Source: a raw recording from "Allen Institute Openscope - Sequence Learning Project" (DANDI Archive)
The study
Head-fixed mice on a running wheel passively watch three 2 s greyscale natural movie clips (A, B, C) while two-photon imaging covers four visual cortical areas at two depths each. It asks whether cortical neurons come to predict a learned sequence, and whether several areas share this.

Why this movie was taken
It is one of many routine recordings, not chosen for its content. It excerpts a training session (A-B-C repeats 207-217 of 500, 21 min in; three earlier A-B-C training sessions on record). Awake female mouse 703102, 142 days, Cux2-CreERT2;Camk2a-tTA;Ai93(TITL-GCaMP6f); primary visual cortex (V1), 159 µm deep. GCaMP6f in upper-layer excitatory neurons brightens when a cell fires. Left: fluorescence. Right: same field as dF/F against each pixel's clip median, 0% (black) to +61% (white), so only increases show; flickering speckle is noise. Pixels 1.21 µm; 142 frames over 59.32 s (about 0.42 s each, four raw frames averaged, blurring fast events). Motion-corrected by the authors, cropped, shrunk and smoothed; single plane. Clips run back to back: A begins at 0.8 s and about every 6 s after, B at 2.8 s, C at 4.8 s. Running speed is about 0 throughout.

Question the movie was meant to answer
Which V1 cells, if any, change in brightness during the repeated sequence, when, and is there any consistent relation to the clips?

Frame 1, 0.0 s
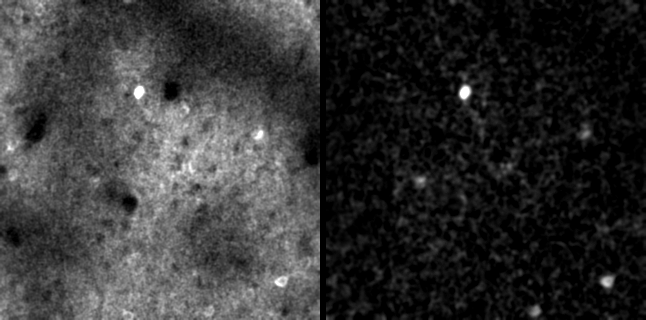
This is a living sheet of upper layer 2/3 in mouse V1. Its excitatory pyramidal neurons receive visual drive from layer 4, from neighbours and from higher areas. When one fires, calcium enters through voltage-gated channels and GCaMP6f brightens within tens to hundreds of milliseconds, then fades over roughly a second, so these frames report bursts rather than single spikes. Several somata appear as rings because the sensor sits in cytoplasm and is largely kept out of the nucleus. The diffuse glow between them is neuropil, the mesh of labelled dendrites and axons. Vessels show as dark holes, since blood carries no sensor, and the broad dim band is probably the shadow of a vessel nearer the surface.

The experiment asks whether cells follow particular clips, or come to anticipate them, after hundreds of A-B-C repeats in a mouse sitting still.

Now, about 1.2 s into clip C, activity is sparse, as is typical of layer 2/3. One soma beside a vessel is far above its own median, so it is probably firing strongly rather than merely expressing more sensor. A ring-shaped cell and a few others are modestly raised, while most of the field is near baseline. One frame cannot separate a response to C from spontaneous firing.

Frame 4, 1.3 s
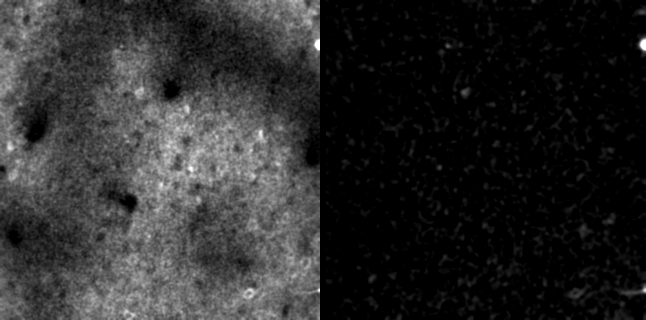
The active set turns over as clip C gives way to clip A at 0.8 s. The soma beside the vessel stays strongly raised to the end of C, then falls almost to its median by 1.3 s. GCaMP6f clears this quickly only once spiking slows or stops, so its burst probably ended near the clip change. The ring-shaped cell raised earlier has also faded, and a smaller one peaked at 0.4 s and declined.

A different soma, cut off by the field's edge, begins to brighten around the transition and is far above its median by 1.3 s. Near the lower edge a thin process lights up, probably a dendrite or axon of an active neuron just outside the crop. Another cell brightens only briefly at 0.8 s.

These changes fit neurons driven by different images, with recurrent excitation and inhibition keeping few active at once. They also fit spontaneous bursts, and with 0.42 s averaging, a response to A cannot be told from anticipation until later repeats.

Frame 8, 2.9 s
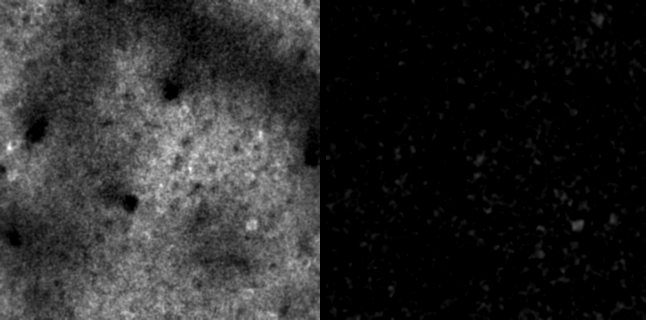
Midway through clip A, layer 2/3 passes activity through a small, staggered set of neurons, then quietens as B begins at 2.8 s. By 1.7 s the edge soma and the thin process have largely faded, while a ring-shaped cell jumps far above its median. At 2.1 s that cell is already declining as a close neighbour peaks, along with a soma beside a vessel and one in the vessel-shadow band that had begun rising at 1.7 s.

The strong neighbour also shows a short process leaving its soma, probably a proximal dendrite carrying calcium from back-propagating spikes. Its signal fades over about 0.8 s, as expected for GCaMP6f clearance, whereas the vessel-side cell is nearly back by 2.5 s, probably after a briefer burst.

Near-coincident firing about 1 s into A could reflect a shared image feature or a spontaneous event. The next A, from 6.8 s, can test this. B's onset brings no strong response yet, though only 0.1 s has passed.

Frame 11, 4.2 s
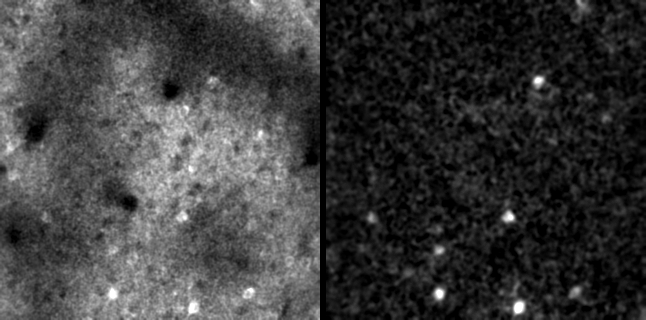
About 0.6 s into clip B, layer 2/3 leaves its quiet spell and recruits a new, larger set of neurons in staggered order. One soma leads at 3.4 s. By 3.8 s it is far above its median, joined by a central soma and one near the lower edge whose short process is probably a proximal dendrite. By 4.2 s the leader has faded sharply and the central cell is declining, while the lower cell stays high. Another soma near the lower edge and one bordering the vessel-shadow band have now joined.

Neuropil also rises slightly across the field, probably because many dendrites and axons are active together, though out-of-focus cells could add to it. V1 usually answers a new image within about 0.1 s, so these delays suggest drive from later images in B rather than its onset. A spontaneous, network-wide rise in activity would look similar; B's return at 8.8 s will help separate them.

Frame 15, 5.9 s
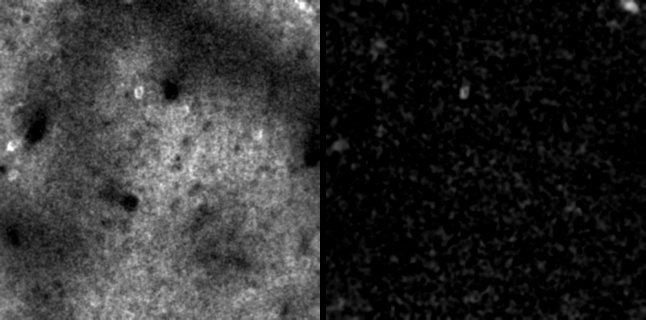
The B-driven or spontaneous burst winds down in layer 2/3, and a smaller, different set takes over as clip C begins at 4.8 s. By 4.6 s most of the earlier cells have dimmed, while one lower-edge soma stays high and several new somata flash briefly. That lower-edge soma has more than halved by 5.0 s, so its firing probably stopped near the clip change.

An elongated structure at the field's corner is quiet at 4.6 s but far above its median at 5.0 and 5.5 s, then fading by 5.9 s. Its timing would suit a response to C's onset, but also activity starting late in B. Other somata peak singly at 5.0 and 5.5 s as neuropil falls.

At 5.9 s, 1.1 s into C, the vessel-side soma that was bursting in the opening frame begins to rise again, still modestly and as a ring. This is close to the same point in C, so the cell may be answering C's later images. One partial repeat cannot exclude coincidence, but it makes purely spontaneous firing less likely.

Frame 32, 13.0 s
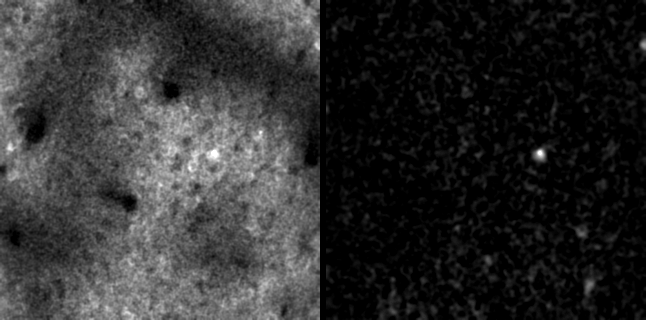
Layer 2/3 now repeats itself across all three clips. The vessel-side soma bursts late in C again, from 6.3 s and from 12.2 s, each time about 1.5 s after C begins and fading as A starts. At 7.2 s, 0.4 s into A, the edge soma is far above its median and the thin lower process lights up with several weaker cells, as at 1.3 s. The edge soma rises again, more weakly, at 13.0 s.

Mid-A activity also returns in part: at 8.0 s the soma in the vessel-shadow band and the ring-shaped cell brighten, as they did around 2 s. In B, a soma with a short process fires at 9.3 s, and the earlier mid-B leader joins it at 9.7 s, more weakly than before. Such matched timing favours neurons driven by particular images, although an unchanging clip order cannot separate this from anticipation.

Other cells are less consistent. A central soma fires strongly at 13.0 s but was quiet at 7.2 s, and the corner structure stays near baseline in the C that began at 10.8 s. Neuropil is low late in A (8.4 s) and higher through mid-B (9.3-10.1 s), so it does not simply follow clip onsets.

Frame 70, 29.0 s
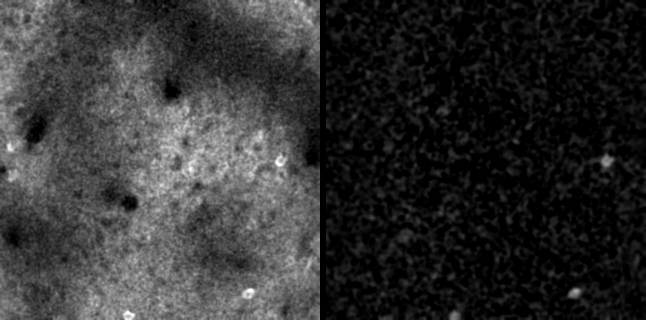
Layer 2/3 now shows strong evidence of locking to the clips. The vessel-side soma bursts late in C at 18.1-18.5 s and again at 24.0-24.4 s, where the burst is brief and gone by 25.2 s. The edge soma rises early in A at 19.4 and 25.2 s, more weakly than in the first two cycles, and the thin lower process shows no clear rise with it at 25.2 s. A second soma joins at 25.2 s, but the central soma active at 13.0 s does not return strongly.

The mid-B leader returns in every B: strongly at 15.6-16.0 s with a central neighbour, at 21.9 s, and at 27.8 s, fading by 28.2 s as others join. These matches suggest image-driven firing that varies in size between repeats; anticipation is not shown.

Mid-A is only partly repeated. At 26.1 s the cell in the vessel-shadow band and three others are modestly raised, but the strong pair of somata seen around 2 s does not return. Early C also varies: it is almost silent at 23.1 s but has three active somata at 29.0 s.

Neuropil is low at 26.9 s and higher mid-B, as in the first cycles, so it appears to follow B's later images.

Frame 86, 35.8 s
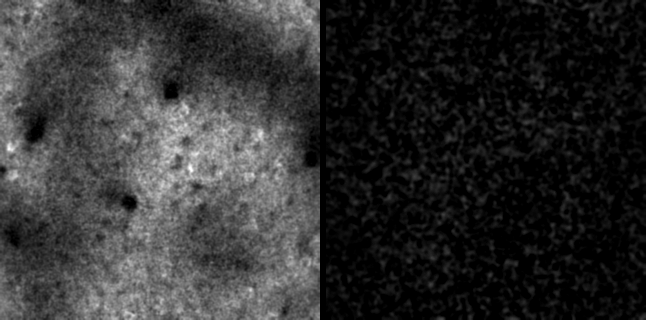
Layer 2/3 adds another repeat that supports clip-locked firing. Late in C, at 30.3 s, the early-C cells have faded and the vessel-side soma fires strongly with another soma near the lower edge, which was also active with it at 0.0, 6.3 and 24.4 s. The vessel-side soma is much dimmer by 31.1 s, as A begins. This is its sixth late-C burst in a row, so it is driven by late C images or anticipates A; a fixed order cannot separate these. The current silence, 1 s into C, falls just before the time at which its bursts have begun.

Just into A, at 31.1 s, the edge soma and thin lower processes light up, then late A is quiet at 32.4 s. About 0.9 s into B, the mid-B leader fires strongly, with calcium in a short process, probably a dendrite, as neuropil rises modestly. It stays high at 34.1 s and has largely faded by 34.5 s. It has now fired in six B clips running, which makes it as regular as the vessel-side soma.

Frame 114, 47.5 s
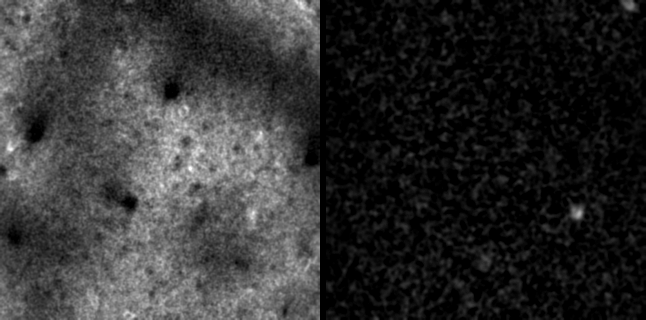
Layer 2/3 repeats its sharpest pattern, a quiet mid-C followed by a strong late-C burst. The vessel-side soma ended the lull of 35.8 s by bursting at 36.2 s. The field is again nearly silent at 41.7 s, 0.9 s into C, and the soma surges by 42.1 s with its lower-edge partner and a third soma. It dims by 42.9 s, just after A begins, and is near baseline by 43.8 s. Late-C images probably drive it, although this fixed sequence leaves anticipation of A possible.

The edge soma again rises early in A, at 37.0 and 43.3 s. About 1 s into A, another staggered group becomes active, including the soma in the vessel-shadow band (37.9 and 43.8-44.2 s), and it quietens by 44.6 s. The mid-B leader fires in both B clips, at 39.5-40.0 and 45.9 s; the second burst is short, only starting at 45.4 s and mostly over by 46.3 s. Neuropil rises modestly with it.

At 47.5 s, 0.7 s into C, a mid-field soma and the corner structure brighten, as both did at 5.5 s.

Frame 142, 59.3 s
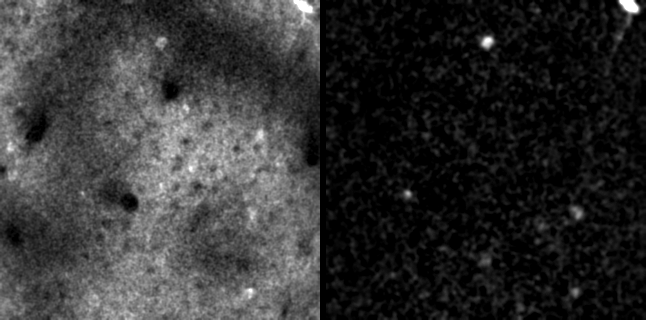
Layer 2/3 closes with clear clip-related firing. The corner structure is far above its median 0.6 s into C at 53.4 s and again now, 0.5 s into C. With 5.0-5.5 s and a weaker 47.5 s, early C is its repeated phase, though it stayed near baseline in several other C clips. A thin process now extends from it, so it is probably a neuron cut off by the crop, with calcium in a dendrite. The mid-field soma seen at 47.5 s returns modestly, and a soma last strongly active at 5.0 s fires again.

The vessel-side soma bursts late in C at 48.4 and 54.3-54.7 s and is near baseline 0.7 s into A, as the edge soma takes its early-A turn (49.2 and 55.1-55.5 s). Early B is quiet at 57.2 s, before the mid-B leader fires at 57.6 s with a staggered group and slightly raised neuropil.

Late A breaks its usual quiet: at 56.4 s one soma fires strongly enough to show calcium in several dendrites, probably from back-propagating spikes, alongside a lower-edge soma. It is the neighbour cell that peaked late in the first A burst, at 2.1 s, so A may be its preferred clip. Both are much dimmer by 57.2 s.

Several cells therefore follow the clips, while others vary between repeats. Image drive explains this most simply; without omitted or reordered clips here, anticipation remains untested.

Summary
Layer 2/3 pyramidal neurons fire sparsely. Excitation from layer 4, neighbours and higher areas drives a few cells at a time, while inhibition probably keeps the rest quiet. GCaMP6f reports their bursts as calcium rises that clear in about a second. Different small groups lead at different phases of the cycle, and three cells kept their place in all ten cycles. The vessel-side soma rose about 1.1-1.5 s into C, usually with a lower-edge partner (8 of 10 cycles). The edge soma peaked 0.2-0.6 s into A, and the mid-B leader 0.7-1.1 s into B. The thin lower process joined early A in about six cycles, and a corner neuron fired early in some C clips (strongly at 5.5, 53.4 and 59.3 s). Neuropil also kept time: it rose 2-3% above its median in mid-B and fell 2-3% below it late in A.

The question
Some V1 cells clearly change in step with the clips. The firmest are the vessel-side soma (late C), the mid-B leader and the edge soma (early A). About a dozen of 78 bright spots returned at the same phase in at least five of nine cycles, more often than shuffled timing predicts. Other firing is inconsistent, such as the central soma at 13.0 s and the dendrite-filling burst at 56.4 s. Running stayed near zero, so locomotion does not explain the rhythm.

This movie alone cannot separate image drive from anticipation, because the order never changed. An earlier recording of the same field can: the clips came in random order, before training, in a running mouse. The matching vessel-side soma fired late in all eight complete C clips, whether A, C or grey followed, and the matching leader fired in all eight B clips whatever preceded them. Their clip timing therefore needs no learned order. The edge soma lay outside that field, so anticipation stays open for it. Learned timing signals do occur in layer 2/3 of V1: after sequence training, activity rises when an expected image is omitted (PMC10849505). No clip was omitted here.

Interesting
1. The vessel-side soma responds in every cycle, but its bursts vary, with those near 12 and 24 s the smallest and no steady trend. Its lower-edge partner was also near baseline at 12 s, though it was weak at 18 s too, when the main burst was full. Arousal or local inhibition might set spike number while the image sets timing. The reliability is clear; the cause is a guess. Comparing burst size with pupil diameter, using unsaturated dF/F, would test it.

2. Two lulls recur: 0.7-1.1 s into C (35.8 and 41.7 s, for example), when at most two spots were active, and late A into early B. Neuropil dips late in A but not in the C lull, so the causes may differ. In the random-order recording neuropil also fell late in A and rose in mid-B, which points to image content rather than sequence. I am fairly sure of the lulls and less sure of their cause. Shuffling the frames and imaging interneurons would separate weak drive from active inhibition.

3. At most burst onsets, faint signal spreads from the vessel-side soma in a few directions, then fades within a frame while the soma stays bright (18.1-18.5 and 42.1-42.5 s). Blur should spread evenly and last as long as the soma, so these are probably dendrites, which may clear calcium faster. Alternatively, only the first high-rate spikes may invade them well. Confidence is moderate. Faster, higher-magnification imaging with sparse labelling would test it.

